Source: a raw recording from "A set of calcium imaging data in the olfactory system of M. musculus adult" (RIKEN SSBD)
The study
In vivo two-photon GCaMP imaging at several levels of the mouse olfactory system (sensory neuron cell bodies, their axon terminals in glomeruli, mitral/tufted cells), comparing activity during nasal airflow and during odors at several dilutions. Narrow strips were scanned at about 28 Hz to follow single sniff cycles.

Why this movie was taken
It is one odor trial of many. A living, tracheotomized mouse receives artificial sniffing (inferred, one cycle per 0.6 s) and butyric acid 1:100 (inferred from the label) for 12 s. Onset is not recorded; about 55 s is an estimate from signal timing in sampled trials of the series. GCaMP3 (brighter when calcium rises) is in mitral/tufted cells, probably dendrites in glomeruli (inferred). Both panels show the same 449 x 24 µm strip, 0.66 µm per pixel, enlarged 3x. Top: fluorescence, lightly smoothed. Bottom: blurred dF/F against the 48-53 s mean; black no change, red to yellow to white increase, blue to cyan decrease. 273 frames, 0.102 s apart, each the mean of 3 scans, cover 48.0-75.8 s of an 81 s recording. No motion or bleaching correction, so movement can mimic signal.

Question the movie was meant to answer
Does fluorescence in this strip change with the sniff cycle or around the odor period, and if so where, when and in which direction?

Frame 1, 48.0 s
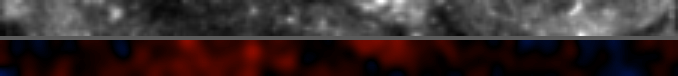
Mitral and tufted cells, the output neurons of the olfactory bulb, carry GCaMP3 here, and the strip probably cuts through their dendritic tufts in several glomeruli. In each glomerulus, axons of sensory neurons that share one odorant receptor release glutamate onto these tufts, while periglomerular and short-axon cells shape or suppress the response. Calcium enters the dendrites through glutamate receptors and voltage-gated channels, so GCaMP3 reports excitation, smoothed by its slow kinetics. Airflow alone can also drive activity, since many sensory neurons are known from other work to be mechanosensitive. The trial therefore asks what butyric acid adds to, or takes away from, activity paced by artificial sniffs every 0.6 s.

The network is now in its pre-odor state, presumably under airflow alone. Resting GCaMP3 fluorescence shows patches of bright, mottled neuropil, probably glomerular, separated by dimmer tissue. Calcium signal sits slightly above baseline in a dim stretch and the neighbouring bright central patch, and slightly below in parts of the brightest end patch. This weak patchwork could be one phase of the sniff cycle, spontaneous activity, photon noise or small brain movement; a single frame cannot separate them, and the baseline average itself includes this moment.

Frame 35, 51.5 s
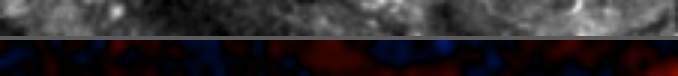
The output-neuron dendrites are not silent before odor: some glomeruli carry a small calcium rhythm paced at about 0.6 s, the inferred artificial-sniff interval. It is clearest in the bright central patch, whose GCaMP3 signal crests near 48.6, 49.2, 49.8, 50.4 and 51.0 s and at first swings by 15-19% of baseline between trough and crest. The dim stretch swings more weakly at nearly the same times, while the brightest end patch barely takes part. Whole patches rise together, and the tissue moves by no more than about 0.2 µm at this rate, so brain pulsation is an unlikely source. Airflow acting on mechanosensitive sensory axons, with glutamate released at each sniff, explains it better; trace odor in the airstream cannot be excluded.

From about 51 s the crests and troughs of the bright central patch both sit lower. The tissue has drifted by roughly 0.7 µm across the strip, and this patch lies on the scan edge, so drift is a more likely cause than inhibition. No glomerulus has switched on or off.

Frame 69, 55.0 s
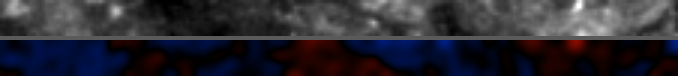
The mitral/tufted dendrites show no odor response yet, and the airflow-paced rhythm continues. The bright central patch crests near 52.2, 52.8, 53.3, 53.9 and 54.6 s, and the neuropil beside it follows, low at 54.3 s and high again at 54.6 s. Such regular beating, shared by several glomeruli but nearly absent from the brightest end patch, fits glutamate released at each sniff from mechanosensitive axons better than noise or free tracheal breathing, which need not keep the 0.6 s interval.

Slow offsets ride on the rhythm. The end patch opposite the brightest one and the bright central patch average slightly below baseline, while the brightest end patch is about 2% above it by 54-55 s. These dips begin before the estimated onset, so odor-evoked inhibition is an unlikely cause. The tissue now sits roughly 0.7 µm from where it began, which accounts for most of the loss in the bright central patch; in the end patch a slight tilt or focus change, or a drop in tonic input, may add to it. A brief tissue twitch of about 1 µm passes at 53.3 s.

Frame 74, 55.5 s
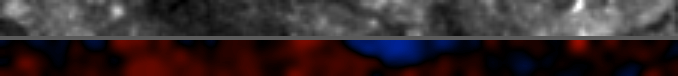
The dendritic network passes through one more airflow cycle, and the first hint of a new input appears at its end. Neuropil beside the bright central patch stays above baseline throughout, strongest near 55.2 s. The bright central patch starts slightly below, rises to just above baseline at 55.2 s, then sinks to its lowest at 55.5 s. This rise and fall continues the 0.6 s beat of the preceding seconds, as airflow-paced glutamate release would.

The low at 55.5 s, about 12% below baseline, matches earlier troughs of this patch, so it needs no fresh inhibition or sudden movement. Its hugging of the scan edge reflects where the patch lies, with the slow drift of the last seconds lowering its average.

At 55.5 s, the dim stretch and the neighbouring end patch turn weakly positive within one frame, most clearly at a small spot beside the end patch's dark border. This could be the first odor input. It could also be an airflow sniff, but the previous crest came only 0.3 s earlier, so an ordinary one is not due; the rise must persist or recur to count as a response.

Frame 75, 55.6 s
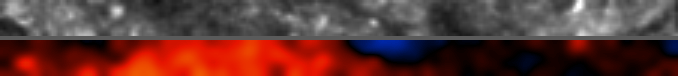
Mitral/tufted dendrites in the dim stretch have now probably begun their first strong odor response. Within one 0.1 s frame, GCaMP3 signal jumps well above baseline across about 150 µm, from the edge of the neighbouring end patch into the mottled neuropil that borders the bright central patch. That span could hold one large glomerulus or two adjacent ones. The steep, nearly simultaneous rise suggests a synchronized glutamate volley from sensory axons, perhaps as one sniff delivers butyric acid, followed by calcium entry through glutamate receptors and voltage-gated channels.

The low resting signal inflates dF/F, but raw fluorescence rises too, while bright landmarks elsewhere hold their positions, so gross movement is unlikely. The weak rise at 55.5 s now looks like the leading edge of this event, which is already about three times larger than any airflow swing seen in this tissue.

The brightest end patch has gained only about 5%, so the drive is uneven. The bright central patch stays out of the rise, at its trough; whether its usual airflow crest follows within 0.2 s will show if it is being held down.

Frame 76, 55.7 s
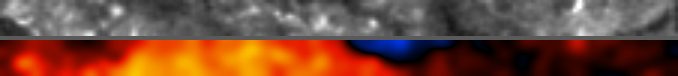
The mitral/tufted dendrites are still taking up calcium, so the event has now grown over successive 0.1 s frames and is hard to dismiss as flicker. GCaMP3 signal climbs further in the dim stretch, to about 55% above baseline, and fine processes there and in the mottled neuropil beside the bright central patch brighten in raw fluorescence while keeping their positions. Continued glutamate input and dendritic firing probably sustain the rise, although GCaMP3's lag would stretch even a brief volley.

The elevated zone now covers much of the neighbouring end patch and reaches across the mottled neuropil, roughly 250 µm in all. Most of this tissue was already weakly positive, so one footprint growing stronger explains it better than a wave travelling between glomeruli; several glomeruli may share the drive.

The bright central patch remains about 14% below baseline, just when its airflow beat should be climbing back toward a crest. A missing rise, without a deeper dip, is what sustained suppression or loss of airflow-driven input would give, though one cycle cannot prove it. The brightest end patch is only slightly above baseline.

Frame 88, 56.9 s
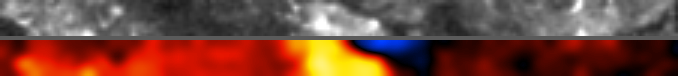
The mitral/tufted dendrites now respond unequally from one sniff to the next, and the odor drive has separated into at least two units. The dim stretch peaks near 55.8 s at about 60% above baseline and then falls, with a weaker rebound at 56.4 s. The mottled neuropil beside the bright central patch, probably one glomerulus and here called the central glomerulus, reaches about 65% at 55.9 s, dips, then surges to about 120% at 56.5 s and is fading by 56.9 s. It fills a sharply bounded zone about 70 µm long, and its bright processes hold position.

Peaks about 0.6 s apart fit sniff-paced glutamate release. Rising odor concentration may have driven the second surge, while receptor adaptation or inhibition of sensory terminals may have weakened the dim stretch.

The brightest end patch joins in: it rises to about 23% at 55.9 s and 20% at 56.5 s before halving, so the first two sniffs excite even this tissue transiently. The bright central patch does the opposite. It stays 12-17% below baseline and its airflow crests nearly vanish, which favours suppression, or loss of its airflow input, over a simple shift of the tissue.

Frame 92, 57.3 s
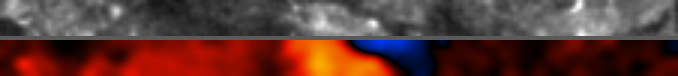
The mitral/tufted dendrites pass through another, weaker activity cycle, then clear calcium together. The central glomerulus and the dim stretch brighten slightly around 57.0 s, about one sniff after the 56.5 s peak, before both fall by 57.3 s. This third, modest peak strengthens the case for sniff-paced glutamate release. The neighbouring end patch starts to fall sooner and reaches baseline in places, while the central glomerulus stays about 50% above it. Drive there is probably stronger, or its larger calcium load and GCaMP3's slow decay outlast the gap between sniffs.

The bright central patch that flanks the central glomerulus remains near 15% below baseline, and the darker tissue at its far margin slips slightly below too. That margin dipped as far before odor, so its change may be drift. The patch itself has now stayed low through three sniffs that would each have lifted it before odor, which makes sustained suppression, or reduced glutamate from its own sensory axons, more plausible. In other work, calcium suppression in mitral/tufted glomeruli was nearly always matched by a fall in glutamate input (PMC8059884).

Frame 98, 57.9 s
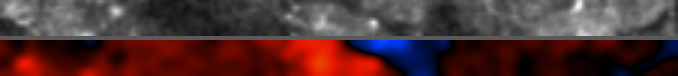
The mitral/tufted dendrites go through a fourth cycle of excitation. In the central glomerulus, GCaMP3 signal recovers from a shallow trough at 57.4 s, peaks at 57.6-57.7 s and falls quickly by 57.9 s. Peaks near 56.5, 57.0 and 57.6 s match the inferred sniff interval, supporting repeated glutamate volleys; the tissue shows no movement large enough to mimic them. The neighbouring end patch leaves its trough about 0.1 s sooner, crests near 57.5 s and again decays first, probably because its sensory input arrives sooner or ends faster.

By 57.9 s the central glomerulus is below its level at 57.3-57.4 s, and this crest is less than half the one at 56.5 s, so drive has weakened over the first sniffs. Receptor adaptation or presynaptic inhibition could do this.

The flanking bright patch stays 13-18% below baseline through both rise and fall, with only a small ripple. Its border runs along a dark seam beside the central glomerulus, so it probably is a separate glomerulus under sustained suppression or deprived of its airflow-driven input. Displacement alone is unlikely, because the same small offset existed before odor with a milder dip.

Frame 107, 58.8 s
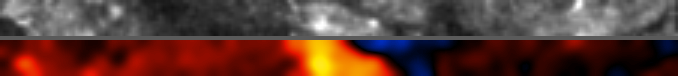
The mitral/tufted dendrites of the central glomerulus complete a fifth excitation cycle and start a sixth. GCaMP3 signal jumps between 58.0 and 58.2 s, decays until 58.6 s, then returns by 58.8 s to about the same height. The 0.6 s spacing continues the sniff rhythm, and the abrupt rise with slower decay suggests brief glutamate volleys followed by calcium clearance and indicator lag. Raw fluorescence brightens in place, while distant landmarks hold position.

The crests at 57.6, 58.2 and 58.8 s, about 50-60% above baseline, no longer decline, so the steep early loss has ended and this glomerulus has settled into a plateau of repeated responses. The dim stretch barely joins the 58.2 s volley, sinks to a few percent above baseline by about 58.5 s, and recovers weakly at 58.8 s. Its input is probably weaker or adapts further.

The flanking patch stays low and becomes slightly shallower, not deeper, with each surge. This favours sustained suppression or lost airflow input over fresh inhibition each sniff; the shallow ripple may be residual airflow drive or light scattered from its neighbour.

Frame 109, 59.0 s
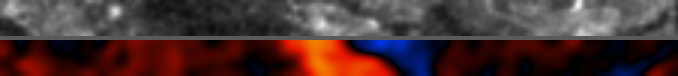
The mitral/tufted dendrites are between volleys, clearing calcium after the sixth excitation cycle. In the central glomerulus, GCaMP3 signal falls steadily from about 60% above baseline at 58.8 s to about 40% at 59.0 s and its brightest processes dim in place, yet the tuft stays well above baseline. As before, calcium and indicator signal outlast the gap between sniffs, so successive volleys ride on a sustained elevation.

The neighbouring end patch sinks to about 5% above baseline, dipping slightly below in places, and the dim stretch weakens too. The end patch drops to similarly low levels between the preceding sniffs, so this looks like its normal trough: a smaller calcium load that nearly clears each cycle. Its small hot spot falls in step with the rest of the patch but stays higher, as more strongly driven dendrites would.

The flanking patch deepens slightly as the excitation fades. Inhibition outlasting the volley could do this, but so could less scattered light from the central glomerulus, or its own faint airflow ripple returning to trough.

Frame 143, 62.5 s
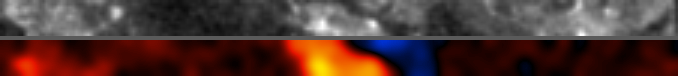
The mitral/tufted dendrites of the central glomerulus now hold a steady response, one volley per sniff. GCaMP3 signal crests near 59.4, 60.1, 60.7, 61.3, 61.9 and 62.4 s, each about 55-60% above baseline, and falls to about 30% in every trough. Averaged over whole sniffs, the signal stays near 42% throughout. Glutamate drive and its limits, adaptation and presynaptic inhibition, have therefore come into balance: each sniff delivers a similar volley, and calcium from it has not cleared before the next arrives. In other work, glomeruli given repeated odor sniffs may facilitate, adapt or be suppressed (PMC8059884); this one, after its early decline, does none of these.

The neighbouring end patch keeps the same beat at lower amplitude, from about 5 to 15% above baseline, and its hot spot follows from about 10-15 to 25-30%. The dim stretch has sunk to only a few percent. The brightest end patch is now about 3% above baseline.

The flanking patch stays about 15% below baseline and does not deepen with the volleys, so suppression is tonic and does not follow each output burst of the central glomerulus.

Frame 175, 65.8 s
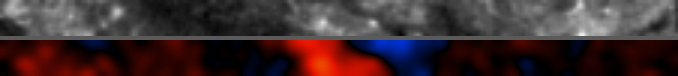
The central glomerulus keeps responding, one volley per sniff, with no clear decline before the last sniff of this interval. GCaMP3 signal in its mitral/tufted tuft crests near 63.0, 63.6, 64.2, 64.9 and 65.5 s, each about 52-60% above baseline, and returns to about 30% in between; by 65.8 s it lies in the next trough, at about 26%. The sniff-averaged level holds near 42% through 65 s. Glutamate release per sniff is thus nearly constant, so whatever adaptation followed the first sniffs has reached a steady state.

The dim stretch beats weakly, a few percent to about 12% above baseline, and the neighbouring end patch and its hot spot keep their own rhythm at unchanged amplitude. Three glomerular responses therefore persist together at different strengths.

The flanking patch remains 5-19% below baseline, shallowest just after central crests. A brief tissue twitch at 62.6 s carries the strip back to about its starting position, yet this patch is still 12% low, as if suppressed and not merely displaced. Sustained loss of its airflow-driven input, or inhibition from elsewhere, fits better than inhibition tied to each central volley.

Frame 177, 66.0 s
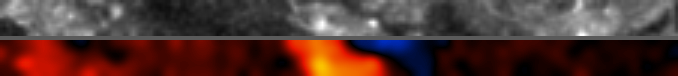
The mitral/tufted dendrites receive another excitatory volley, so the odor drive has not ended. The central glomerulus rises little by 65.9 s, then GCaMP3 signal jumps by 66.0 s and its bright processes intensify in place, as expected if a sniff triggers synchronized glutamate release. At about 46% above baseline, this crest is slightly lower than those of the preceding seconds, so a little adaptation is possible.

The neighbouring end patch and dim stretch already gain signal at 65.9 s, about one frame before the central surge. Such a lead recurs sniff after sniff: over the sustained response the end patch runs about 0.1 s ahead of the central glomerulus and the dim stretch about half as much. Earlier sensory input there, perhaps through a more sensitive receptor or better odor access, is therefore likely; in other work, glomeruli driven by one odor also differ in onset latency (PMC8059884).

The flanking patch becomes shallower as excitation rises, the opposite of fast inhibition driven by this volley. Residual airflow drive or scattered light could give that small ripple.

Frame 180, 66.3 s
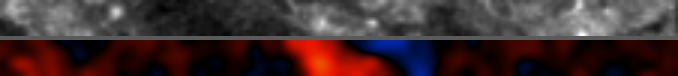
The mitral/tufted dendrites are clearing calcium after this volley, and the glomeruli do so on different schedules. In the central glomerulus, GCaMP3 signal holds its peak through 66.1 s, then falls by 66.2 and 66.3 s while its bright processes dim in place; it remains about 26% above baseline, as after earlier sniffs. The neighbouring end patch has begun to fall by 66.1 s and has lost half its signal by 66.2 s, and the dim stretch slides to a few percent above baseline by 66.3 s. Because the end patch both rose and fell first, as in most sniffs of this response, an earlier or briefer sensory input there is more likely than a one-frame sampling accident.

The end patch's hot spot lingers until 66.2 s before fading. A subset of more strongly driven dendrites could do this, since the spot beats with every sniff.

The flanking patch sinks again by 66.3 s as excitation wanes. Delayed inhibition, less scattered light from its neighbour, or the trough of a faint residual airflow rhythm all fit better than fast inhibition.

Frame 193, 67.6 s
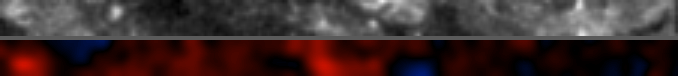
The mitral/tufted dendrites of the central glomerulus take two more volleys and then lose most of their elevation, probably as odor drive ends near the estimated 67 s offset. GCaMP3 signal rises from 66.5 to a peak of about 52% near 66.7 s, dips at 67.0 s, peaks lower, near 42%, at 67.2 s, then drops by 67.6 s to about 14%, well below the two preceding troughs. The 66.7 s peak shows the tuft was still strongly driven; the weaker 67.2 s volley may mean odor was already thinning. Whether another volley follows will test offset.

The flanking patch stays low through both volleys, then climbs from about 10% below baseline at 67.4 s to 6% above at 67.6 s as its processes brighten. Less scattered light should have deepened it, and the tissue has hardly moved yet, so release from odor-linked suppression, or the return of its airflow-driven input, is the best explanation. The next airflow crest is due near 67.8 s and should show it. The neighbouring end patch's hot spot persists, so decline is not uniform.

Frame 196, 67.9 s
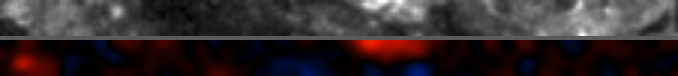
The mitral/tufted dendrites of the central glomerulus miss their expected volley near 67.8 s and fall from weakly elevated to baseline, slightly below in places, by 67.9 s. Fine processes there dim as GCaMP3 signal fades, supporting an end to effective odor drive and clearance of accumulated calcium.

The flanking patch across the seam does the opposite. Its processes brighten abruptly at 67.7 s, reach about 30% above baseline at 67.8 s, when an airflow crest is due, and ease by 67.9 s. This is probably an off-response: a glomerulus held down during odor answers the next airflow sniff more strongly than it did before odor. A brief tissue twitch of over 1 µm at 67.7 s, seen in the end patch's landmark too, may sharpen the jump, but the recovery began before it and the signal stays high once the tissue has returned. The gain hugs the scan edge because the patch lies there; the dark margin opposite stays slightly low. Recurrence at sniff intervals would favour neural activity.

The end patch's hot spot persists without a volley, while the dim stretch returns to about baseline.

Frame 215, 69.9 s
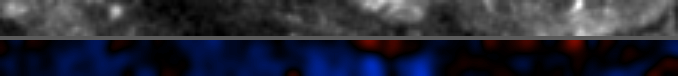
The mitral/tufted dendrites are in a post-odor state of opposite signs. No strong volley appears in the central glomerulus after 67.9 s, which supports an end to odor drive; its GCaMP3 signal slips below baseline and stays there, 4-8% down. Adapted sensory axons answering airflow less, lingering inhibition or calcium-activated potassium currents could cause this modest undershoot. The end patch's hot spot fades to a few percent by 68.2 s, with a brief rebound near 68.9 s.

The flanking patch now carries the strongest signal. It crests near 68.4, 69.1 and 69.6 s at about 30% above baseline and falls to about 10% in between, then to 5% at 69.9 s, which is the next trough. The spacing is the sniff interval and the crests exceed those before odor, so airflow-driven glutamate release has returned in exaggerated form, as after release from suppression. The tissue then lies close to its position during odor, when the patch was low, so displacement does not explain it. The dark margin at the opposite edge stays negative, probably from slow drift.

The dim stretch and neighbouring end patch dip and rise weakly with the same beat.

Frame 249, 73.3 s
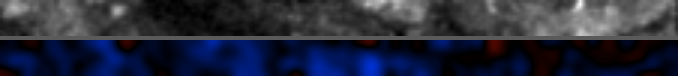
The mitral/tufted dendrites stay in the post-odor state, with a lowered central glomerulus beside a still-beating neighbour. GCaMP3 signal in the central glomerulus remains 5-10% below baseline, with only a ripple of 2-3% at the sniff interval and no strong volley.

The undershoot has now lasted almost five seconds, so a brief potassium-driven afterhyperpolarization is an unlikely sole cause. The dim stretch and neighbouring end patch, which also responded to odor, sit a few percent below baseline, while the brightest end patch, excited only briefly, stays near it. Uniform bleaching would not make that difference; adapted sensory axons or lingering inhibition, by reducing airflow-driven glutamate release, could. Slow drift, which continues in this interval, may add to the smaller losses.

The flanking patch keeps its airflow rhythm, cresting near 70.2, 70.8, 71.4, 72.0, 72.5 and 73.1 s. The crests shrink from about 26% to about 10% above baseline and the troughs sink to or just below it, so the rebound is decaying over several seconds toward the pre-odor rhythm. Moments that look quiet, such as 71.0 s, are troughs.

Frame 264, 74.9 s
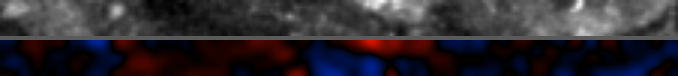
The mitral/tufted dendrites remain without odor drive, and the airflow rhythm goes on over the lowered calcium baseline. The flanking patch crests near 73.8, 74.4 and 74.9-75.0 s at about 10-15% above baseline and falls slightly below it in between, about the size of its swing before odor. The dim stretch and, more weakly, the neighbouring end patch rise with it. The spacing is about 0.6 s, one artificial sniff, and the rises are far weaker than the odor volleys, as expected if airflow alone acts on mechanosensitive sensory axons. The rhythm hugs one scan edge because the patch lies there; the tissue itself moves by only about 0.2 µm at this rate.

The rebound that followed odor has thus mostly faded, and this glomerulus is back near its pre-odor behaviour. The central glomerulus instead stays 5-10% below baseline throughout, so lingering inhibition or reduced airflow drive from adapted axons remains possible there. The brightest end patch stays at baseline, which argues against general bleaching.

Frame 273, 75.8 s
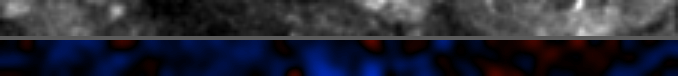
The mitral/tufted dendrites end the recording without odor drive, showing the airflow-paced rhythm over lowered signal. The flanking patch is high at 74.9-75.0 s, low at 75.2-75.4 s, high at 75.5-75.6 s and low by 75.8 s, a cycle of about 0.6 s that matches the inferred sniff interval and the beat seen before odor.

Glutamate released by each airflow sniff probably paces it. The signal drops by nearly 20% of baseline within 0.3 s, but the central glomerulus lost a similar amount just as fast between odor volleys, so this indicator in this tissue can follow such a fall. Small brain movements may add to it, because the patch lies on the scan edge, yet the strip shifts by only about 0.2 µm at this rate.

The dim stretch and the neighbouring end patch rise weakly with the flanking patch, while the brightest end patch stays near baseline and does not join. The central glomerulus remains 5-9% below baseline without a volley. Its strong, local, sniff-spaced excitation from about 55.6 to 67.5 s remains the clearest response, and the flanking patch's loss during odor and rebound afterwards is its mirror image.

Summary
Mitral and tufted cells gather glutamatergic input from sensory axons in glomeruli, where local interneurons can limit it; GCaMP3 reports the resulting dendritic calcium. From 48.0 to 55.4 s, under presumed airflow alone, several glomeruli beat weakly every 0.6 s, most clearly the bright central patch. At 55.5-55.6 s a strong response began, covering about 250 µm of the dim stretch, neighbouring end patch and mottled central neuropil by 55.7 s. The dim stretch peaked near 55.8 s and faded. The central neuropil, a sharply bounded zone about 70 µm long and probably one glomerulus, surged at 56.5 s, weakened over the next two sniffs, then gave a steady volley each sniff until about 65.5 s and slightly weaker ones until 67.2 s. Each volley rode on a sustained elevation, because calcium and indicator signal outlasted the gap between sniffs. Signal reached baseline by 67.9 s and then stayed 5-10% below it. The bright central patch did the reverse: it lost its airflow crests during odor, sat about 15% below baseline, and rebounded to about 30% above at 67.8 s, decaying over several sniff-paced crests.

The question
Yes, on both counts, with limits. Sniff-interval modulation is present before odor (trough to crest about 15-19% in the bright central patch, 5-8% in the dim stretch), grows to about 25-30% in the central glomerulus during odor, and returns to the bright central patch afterwards; no sniff trace was recorded to prove locking. Around the odor period, fluorescence rises in the dim stretch, neighbouring end patch and central glomerulus from about 55.5 to 67.5 s, rises only briefly in the brightest end patch (about 20% at 55.9 and 56.5 s), and falls in the bright central patch. Slow drift of 1-2 µm and brief twitches at 53.3, 62.6 and 67.7 s add small errors, but at matched tissue positions the bright central patch is low during odor and high after it. The onset, fade, volleys and rebound recur in three repeat trials; without blank trials the odor itself cannot be proved the cause.

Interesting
1. The dim stretch fades within three seconds while the central glomerulus settles into a steady response, in all four trials. Faster receptor adaptation or stronger presynaptic inhibition could explain this. The difference is certain, the mechanism is not. Imaging sensory terminals, with and without GABA-B blockade, would help separate them.

2. The neighbouring end patch leads the central glomerulus by about 0.05-0.1 s, on average over the sustained sniffs, here and in the repeats checked. Glomeruli may have distinct sniff latencies, set by receptor sensitivity or odor access. My confidence is fairly high for the lead and low for its cause. Faster imaging aligned to recorded sniffs across concentrations would test it.

3. The bright central patch is airflow-driven, suppressed during odor and rebounds at offset; the loss is weak in one repeat, in which the tissue moved by several micrometres, but the rebound is present in all. My confidence that this is neural is fairly high. Reduced glutamate from its own axons is a leading idea, because calcium suppression in mitral/tufted glomeruli usually accompanies glutamate suppression (PMC8059884); inhibition from other glomeruli remains possible. Imaging glutamate or sensory terminals here, then local GABA blockade, would test it.

